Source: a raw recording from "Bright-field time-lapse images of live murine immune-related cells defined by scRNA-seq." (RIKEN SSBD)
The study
The depositors filmed single live mouse cells, then isolated each with an automated cell picker and profiled it by single-cell RNA sequencing, which gave its type. One set covers three cell lines (T cell, leukemia, hematopoietic progenitor), the other primary blood cells (CD4+ T, CD8+ T and B cells).

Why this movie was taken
It is one of many recordings pairing a cell's appearance over time with its sequenced type; it was not chosen for a particular event. This cell was typed as the hematopoietic progenitor line; the three lines were apparently imaged as a mixture (inferred from the file name). Greyscale bright field, 20x objective, one focal plane, no fluorescent marker; brightness is optical contrast and depends on focus. 30 frames, 1 min apart, 0 to 29 min. The field is a 32 x 32 µm crop, enlarged 4x to 0.08 µm per pixel, with fixed contrast and no frames dropped or averaged. The crop appears to be re-centred on the cell in each frame, so travel cannot be measured. No treatment or stimulus is recorded; medium, temperature and substrate are unknown.

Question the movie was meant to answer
What do the shape, outline and internal texture of this cell look like over 29 min, and do they change?

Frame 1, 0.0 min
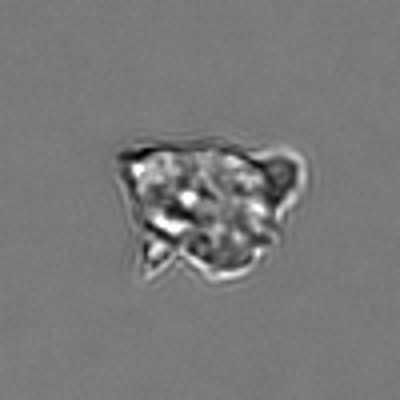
The subject is a single mouse hematopoietic progenitor cell, typed afterwards by sequencing. Progenitors like this one carry a large nucleus in a thin shell of cytoplasm holding mitochondria, vesicles and granules, all bounded by a membrane backed by a contractile actomyosin cortex. In blood cells generally, cortical tension pulls an unattached cell toward a sphere, while actin polymerisation pushes out ruffles and lamellipodia, and local loss of membrane-cortex attachment lets pressure inflate blebs. The balance of these forces sets the outline. With no stimulus recorded, the movie asks how far this cell remodels its outline and interior on its own in 29 min.

At the start the cell is far from round: it spans roughly 15 by 11 µm, with one long, nearly straight side ending in a pointed corner, a smooth rounded lobe at the opposite end, and a small triangular projection set off by a sharp notch. Such corners and lobes suggest an active cortex, probably with some adhesion holding the points out, though one frame cannot separate protrusion from retraction. The lobe is smooth and organelle-poor, as expected of a bleb or a broad actin-filled protrusion. The cell body is coarsely granular, probably with vesicles or other refractile organelles, and no nuclear boundary can be resolved in this single focal plane.

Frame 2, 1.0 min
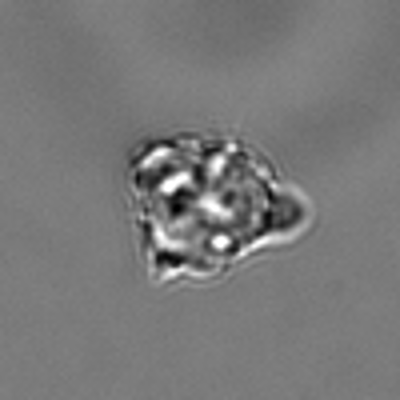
Within one minute the progenitor redraws most of its outline, so its cortex is clearly active rather than holding a fixed shape. The long straight side has bowed into an arc and its pointed corner has been drawn in by about 1 µm, as expected if actomyosin tension pulled in a point that lost its anchorage. The notch has almost filled, leaving the former triangular projection as a small corner on the main body, perhaps still adherent.

A smooth, organelle-poor lobe persists at the same end but sits about 3 µm further along the margin. Simple rolling would have carried the opposite corner round too, and it stayed, so the lobe either shifted or was replaced by a new one between frames. Its sharp boundary with the granular cytoplasm still fits either a bleb or an actin-rich protrusion.

The refractile bodies inside have rearranged too, probably stirred by the deforming cortex, though movement through the focal plane contributes.

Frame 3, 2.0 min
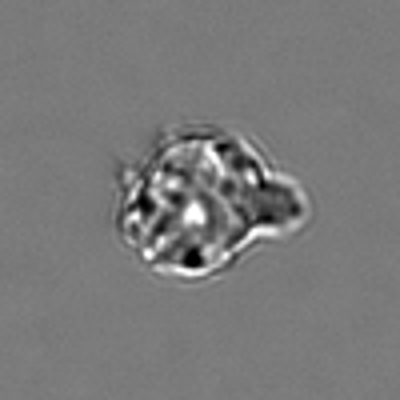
The progenitor rounds up its main body while keeping its smooth lobe. The lower corner left from the former triangular projection has been pulled into a continuous curve, as expected if its anchorage was released and cortical tension drew the edge in. The angular shoulder above it has rounded too. The margin opposite the lobe now carries small knobs and a short projection, probably little blebs or ruffles, or membrane gathered as the edge retracted.

Unlike in the previous interval, the lobe keeps its position and its length of about 3 to 4 µm. The sharp boundary at its base has softened, so smooth cytoplasm now grades into the body. Cytoplasm may have flowed in as a barrier of old cortex broke down, though a focus change could do the same. Blebs in other cells often retract within a minute or two, so this does not yet exclude one.

Organelles have again been rearranged. A faint curved line within the body might be a nuclear edge, but one focal plane cannot confirm it.

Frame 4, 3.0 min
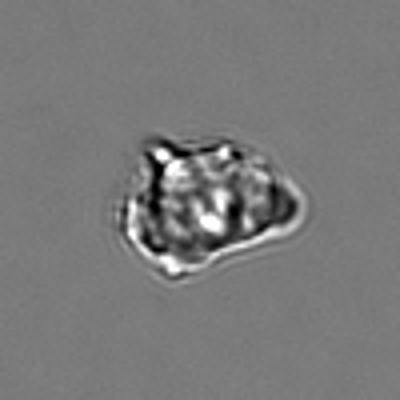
The progenitor reverses its brief rounding and becomes angular again, while its smooth lobe merges into the body. The neck at the lobe's base has disappeared, leaving a nearly straight lower edge. Granular cytoplasm now reaches further in, and the organelle-poor cap has shortened from about 4 to 2.5 µm. The tip hardly moves relative to the body, so the lobe seems to be filling and broadening at its base more than being pulled back. This favours real cytoplasmic inflow over the focus change considered earlier, and fits either an ageing bleb or a protrusion being taken over by the advancing body.

The margin above the body has sunk into a shallow concavity between two refractile points, and a blunt corner has formed on the opposite side. Cortex contracting between adhesions or stiff actin-rich folds could produce this. On the side away from the lobe, the small knobs have given way to a smoother rim and a faint, thin flap, perhaps a ruffle. The possible nuclear edge is no longer visible, so it remains unconfirmed.

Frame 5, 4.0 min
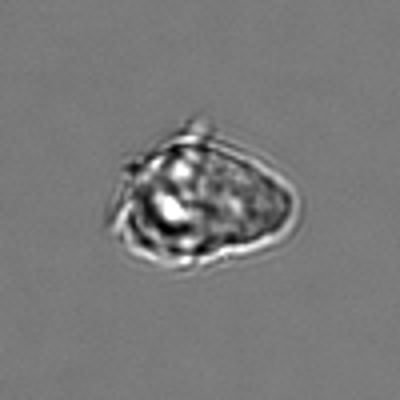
The progenitor takes on a smooth teardrop shape and becomes more clearly polarised, with its former lobe now absorbed into a broad, tapering end. Granular cytoplasm reaches almost to the tip and no organelle-poor cap remains, which supports the inflow inferred at 3 min. The tip stays about as far from the body as before, so this end has widened and filled rather than collapsed. That argues against simple bleb retraction.

The concave margin between the two refractile points has sprung out into a convex curve, and the blunt lower corner has gone, probably because local contraction or anchorage relaxed. Only a projection about 1 µm long and a small knob remain on that margin, perhaps membrane folds or residual adhesions.

Inside, large refractile bodies now lie mostly in the wide end, while the tapering half is finely textured. Organelles may have been pushed rearward by cortical flow, or the nucleus may occupy the finer region; tilting of the cell in the focal plane could contribute. With travel unmeasurable, this polarity does not establish migration.

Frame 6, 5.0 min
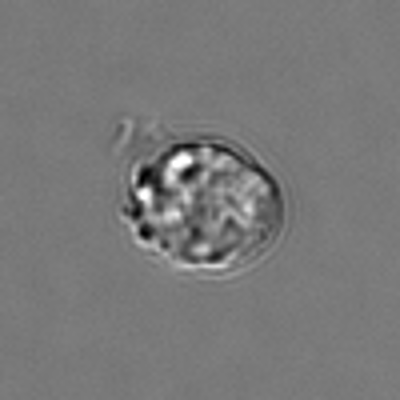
The progenitor loses its teardrop shape within a minute and rounds up, shortening from about 14.5 to 12.5 µm while its width stays near 10 µm. The tapering end becomes a broad dome, so the polarity noted at 4 min was transient. Probably the tip lost its anchorage or actin support, and cortical tension with internal pressure spread its contents sideways. A smooth, organelle-poor crescent 1 to 2 µm deep now borders part of this dome, perhaps a shallow new bleb or a thin lamella.

The opposite margin is rougher, with several small dark knobs, as expected if retracting membrane gathered into folds or little blebs. The earlier projection is no longer visible in its former place. A faint curved strand lies beyond the rough side with no visible connection to the cell; it could be an out-of-focus membrane fibre or unrelated material.

The largest refractile body has disappeared from its central position, and bright bodies now lie nearer the rough margin. Organelles probably moved as the body deformed, but the fainter rim suggests that focus also shifted.

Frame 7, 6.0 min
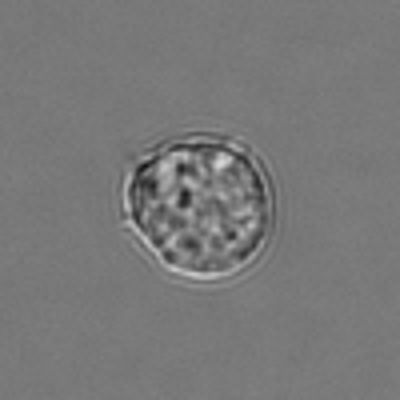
The progenitor continues rounding and is now almost circular, about 11 by 10.5 µm. Its projected area falls only slightly, by less than a tenth, so it has mainly redistributed its contents rather than shrunk. Cortical tension probably now outweighs protrusion and adhesion around most of the margin. The organelle-poor crescent on the former dome has disappeared and granular cytoplasm reaches close to that edge, as expected if a shallow bleb or lamella filled or was drawn in.

The rough side has smoothed, its knobs giving way to a continuous rim, so they were probably transient folds or little blebs taken back into the surface. One flattened facet about 4 µm long remains, with a tiny spur at one end, perhaps a last adhesion or a stiffer patch of cortex.

The brightest refractile bodies have faded, and contrast across the cell is about half what it was at 4 min. It falls as the surface smooths, so part of the earlier coarse pattern may have been folds and ruffles on the cell's upper or lower face acting as small lenses, rather than organelles. A focus shift could also explain it, along with the loss of the outside strand, whose identity remains unresolved.

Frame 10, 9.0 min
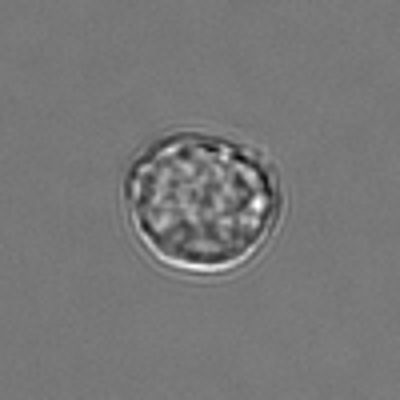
The progenitor stays broadly rounded but does not go quiet: its surface activity is now confined to one side. The flattened facet and its spur are gone by 7 min, consistent with release of a last adhesion or stiff cortical patch. A fine spike about 1 µm long stands on the neighbouring margin, and a blurred flap reaches 1 to 2 µm beyond the same flank, probably a membrane fold or lamella lying above or below the focal plane. At 8 min the flap is no longer visible and the opposite two-thirds of the outline is smooth and taut, but a band of overlapping folds about 7 µm wide covers one side. These folds look more like actin-driven ruffles, or slack membrane gathered by contraction, than smooth, inflated blebs.

By 9 min most folds have been absorbed and the cell is slightly oval, about 12 by 11 µm. A narrow organelle-poor margin lies on part of the formerly folded side, perhaps a shallow lamella or bleb, with only a faint fold farther along. Activity may have travelled along the cortex. A bright refractile body lies on the same flank at 8 and 9 min, but the texture around it is so changed that one organelle cannot be followed, so rotation of the cell remains open.

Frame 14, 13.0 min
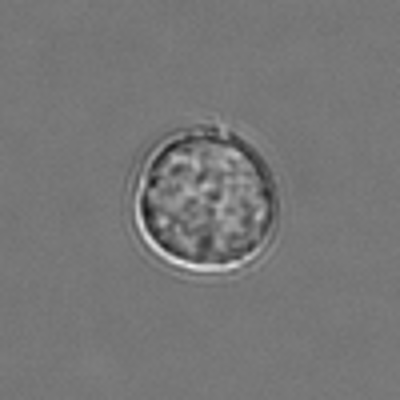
The progenitor completes its return to a nearly circular outline, about 11 µm across, and then holds it, with only small excursions of the surface. Most of the change comes by 10 min, when the oval shortens and the folds recede, probably because cortical tension evens out around the margin. At 11 min a shallow, organelle-poor crescent about 1 µm deep borders one side of the body, with a distinct inner boundary. It has largely gone from there a minute later, which suits a small bleb or a thin lamella. By 13 min a fine tuft about 1 µm long stands on another stretch of margin, perhaps a microvillus-like spike or a membrane fold. Weak adhesion would allow this roundness, but attachment cannot be seen.

A bright refractile body near the rim appears about a quarter-turn further round by 11 min. If it is the same organelle, it was carried by cytoplasmic flow or cell rotation. The rest of the interior shows no clear matching turn, and its texture changes too much from minute to minute for one body to be followed with confidence. Its later fading may be a focus change.

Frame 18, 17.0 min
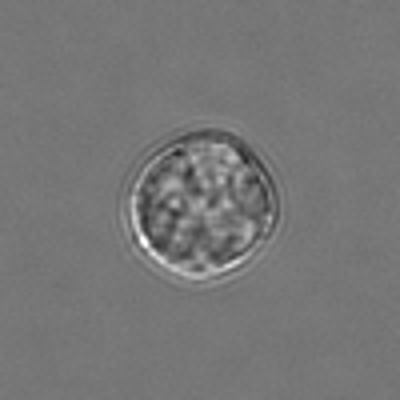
The progenitor stays round for three more minutes, then its margin turns mildly angular again, so the rounded state was a pause in remodelling rather than an end point. The fine tuft is gone by 14 min, as expected of a transient spike or fold, leaving a shallow rise there that is smoothed by 15 min. At 16 min the outline is still nearly circular, with only a small cleft and a pale patch along the rim. By 17 min blunt corners stand on two parts of the margin with a flatter stretch between them, probably from uneven cortical tension or new weak adhesion. The diameter stays near 11 µm, so the cell is redistributing its contents rather than clearly swelling.

The interior does not keep its pattern beneath this calm surface: from one minute to the next it looks little more alike than frames several minutes apart. Organelles may be stirred by cytoplasmic flow, the cell may be tumbling, or focus may vary. A bright body near the rim at 15 min lies about a sixth of a turn from one seen at 16 min, but they cannot be shown to be the same.

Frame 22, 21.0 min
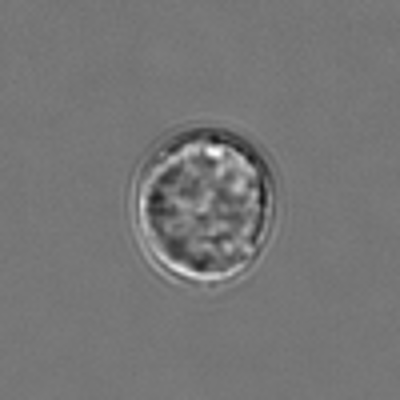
The progenitor resumes mild remodelling, then settles into a smooth, slightly elongated shape rather than returning to a circle. At 18 min one side is drawn into a blunt taper. By 19 min the opposite side carries a broad, granule-filled corner with a small cleft at its base. Because cytoplasm already fills this corner, it looks more like the cell body bulging between contracted or adherent patches of cortex than a fresh, clear bleb. It is gone by 20 min, and the cell narrows to about 10.5 by 12 µm by 21 min, as expected if uneven cortical tension squeezes it along one axis.

At 21 min an organelle-poor crescent, roughly 1 µm deep, borders one end, perhaps a shallow bleb or lamella, though focus can thicken this dark rim.

A refractile body lies just inside that end from 19 to 21 min and hardly moves. If it is one organelle, it argues against large in-plane rotation over these two minutes and suggests that the earlier stirring was intermittent.

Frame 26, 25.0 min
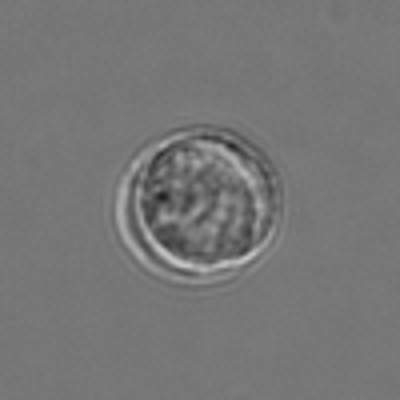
The progenitor gains its largest outline change so far, so the smooth shape at 21 min was only a lull. By 22 min a clear, organelle-free cap about 4 µm deep spans much of one side, while the granular body stays round, near 10.5 µm across. A giant bleb is a good candidate, with membrane torn off the cortex and cytosol flowing in ahead of the organelles.

The cap falls to about 2.5 µm at 23 min and 1 µm at 24 min, yet this is probably not simple retraction. At 23 min a second arc shows through the opposite flank of the granular body, and with the cap it makes a closed, nearly round outline 10 to 11 µm across. At 24 min this clear disc is almost concentric with the body, and at 25 min it is offset again by nearly 2 µm, leaving crescents on opposite sides. Its fitted diameter changes little, so it seems to have shifted above or below the cell rather than shrunk.

A sphere that size would hold about as much as the cell, while the granular body has not narrowed. The disc may therefore be a flattened bleb, a balloon filled by water uptake, or a separate clear cell or ghost that drifted in. Blebs in other cells usually retract within 1 to 2 min (PMC4632591), while large persisting blebs also occur in lytic death (PMC6994697), so injury cannot be dismissed. The interior looks less contrasted by 25 min, perhaps because it overlaps the disc or focus shifted.

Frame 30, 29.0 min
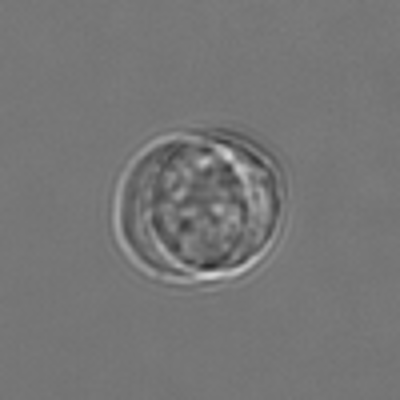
The progenitor is now plainly overlapped by a second, clear disc, and the two shift against each other; the paired crescents at 25 min were the two edges of this overlap. At 26 min the pair is about 14 µm long, and each outline can be traced as a closed curve 10 to 11.5 µm across. Granules fill one disc right to its outer edge, whereas the part of the other that lies clear of it is smooth and organelle-poor. Bulges peeling off opposite ends of one body fit this less well, because each inner arc continues the outer arc of the opposite side.

The centres lie about 3 µm apart at 26 min, 2 µm at 28 min and 2.4 µm at 29 min. The clear crescent therefore narrows and widens mainly as the discs slide or tilt, with no clear change in the size of either. The clear disc is probably a giant bleb or membrane balloon lying above or below the body, filled with cytosol or dilute fluid; a flattened ghost or a second, transparent cell remains a real alternative, since no connection can be seen.

The granular body keeps the width it had when round, so the longer outline does not show that it has swollen. A clear structure lasting this long could come from a persistent bleb in a living cell or from early lytic injury, and bright field cannot separate them. The movie ends with both outlines intact and no visible rupture.

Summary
In a progenitor like this, actomyosin tension rounds the cell, while actin protrusion, adhesion and pressure-driven blebbing distort it. This cell appears to have shifted between these influences. From 0 to 4 min it was angular and changed within each minute: corners were drawn in, a notch filled, and a smooth, organelle-poor lobe filled with granular cytoplasm as the cell became a teardrop. By 6 min it was nearly circular, probably because cortical tension outweighed protrusion and adhesion. A blurred flap stood off one flank at 7 min and folds covered one side at 8 min, then from 10 to 16 min it stayed close to round, about 11 µm across, with small, brief surface excursions. Mild corners and elongation followed from 17 to 21 min. At 22 min a clear cap about 4 µm deep appeared. From 23 min it could be seen as part of a closed, clear disc, 10 to 11 µm across, overlapping the granular body; it kept about this size while its offset fell to under 1 µm at 24 min, rose to 3 µm at 26 min and was 2.4 µm at 29 min. It is probably a giant bleb or membrane balloon above or below the cell, but a separate clear cell or ghost is possible. Both outlines were intact at 29 min, with no visible rupture.

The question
The movie answers this clearly for outline, partly for texture. The outline changes greatly: angular and notched at 0 min, angular with a blunt lobe at 3 min, nearly circular with one flat facet at 6 min, round with blunt corners at 17 min, and two overlapping discs together about 13 by 12 µm at 29 min. The texture goes from coarse and bright (0 to 4 min) to about half that contrast from 6 min, as the surface smooths, so surface folds as well as organelles may have made the early pattern. While the cell is round, its interior pattern is largely lost within a minute, whereas one T cell filmed the same way keeps much of its pattern over that time; flow, tumbling and focus cannot be separated. At the end a granular disc overlaps a smooth one. Nuclear shape, thickness, volume, viability and travel remain unresolved, and one cell cannot define its type.

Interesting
1. The cell seems to change its mode of remodelling, from corners and folds early to a large clear disc from 22 min. If the disc belongs to the cell, this could mean lost adhesion, or rising pressure with weaker membrane-cortex attachment. Confidence in the shape change is high, in the cause low. Test: image actin, myosin and membrane together, with interference reflection for adhesion, and inhibit myosin or Arp2/3.

2. The clear disc changes its offset but hardly its size, whereas the first lobe filled with granules within minutes. It could be a giant bleb carried around the cell, a water-filled membrane balloon, or a second object drifting against it. Confidence in two closed outlines is high, in their identity low. Test: confocal stacks with membrane, F-actin and DNA labels, and a cytosolic dye to show continuity.

3. A clear structure lasting at least 7 min outlives the 1 to 2 min retraction described for ordinary blebs (PMC4632591), and large persisting blebs also occur in lytic death (PMC6994697). Yet the granular body is no wider than when it was round; the combined outline is only about 10 to 20% larger at 29 min than at 6 min, and the overlap accounts for it. Confidence that the outline does not show swelling is moderate, in cell health low. Test: measure volume in 3D, vary light dose and osmolarity, and add viability and annexin V dyes.

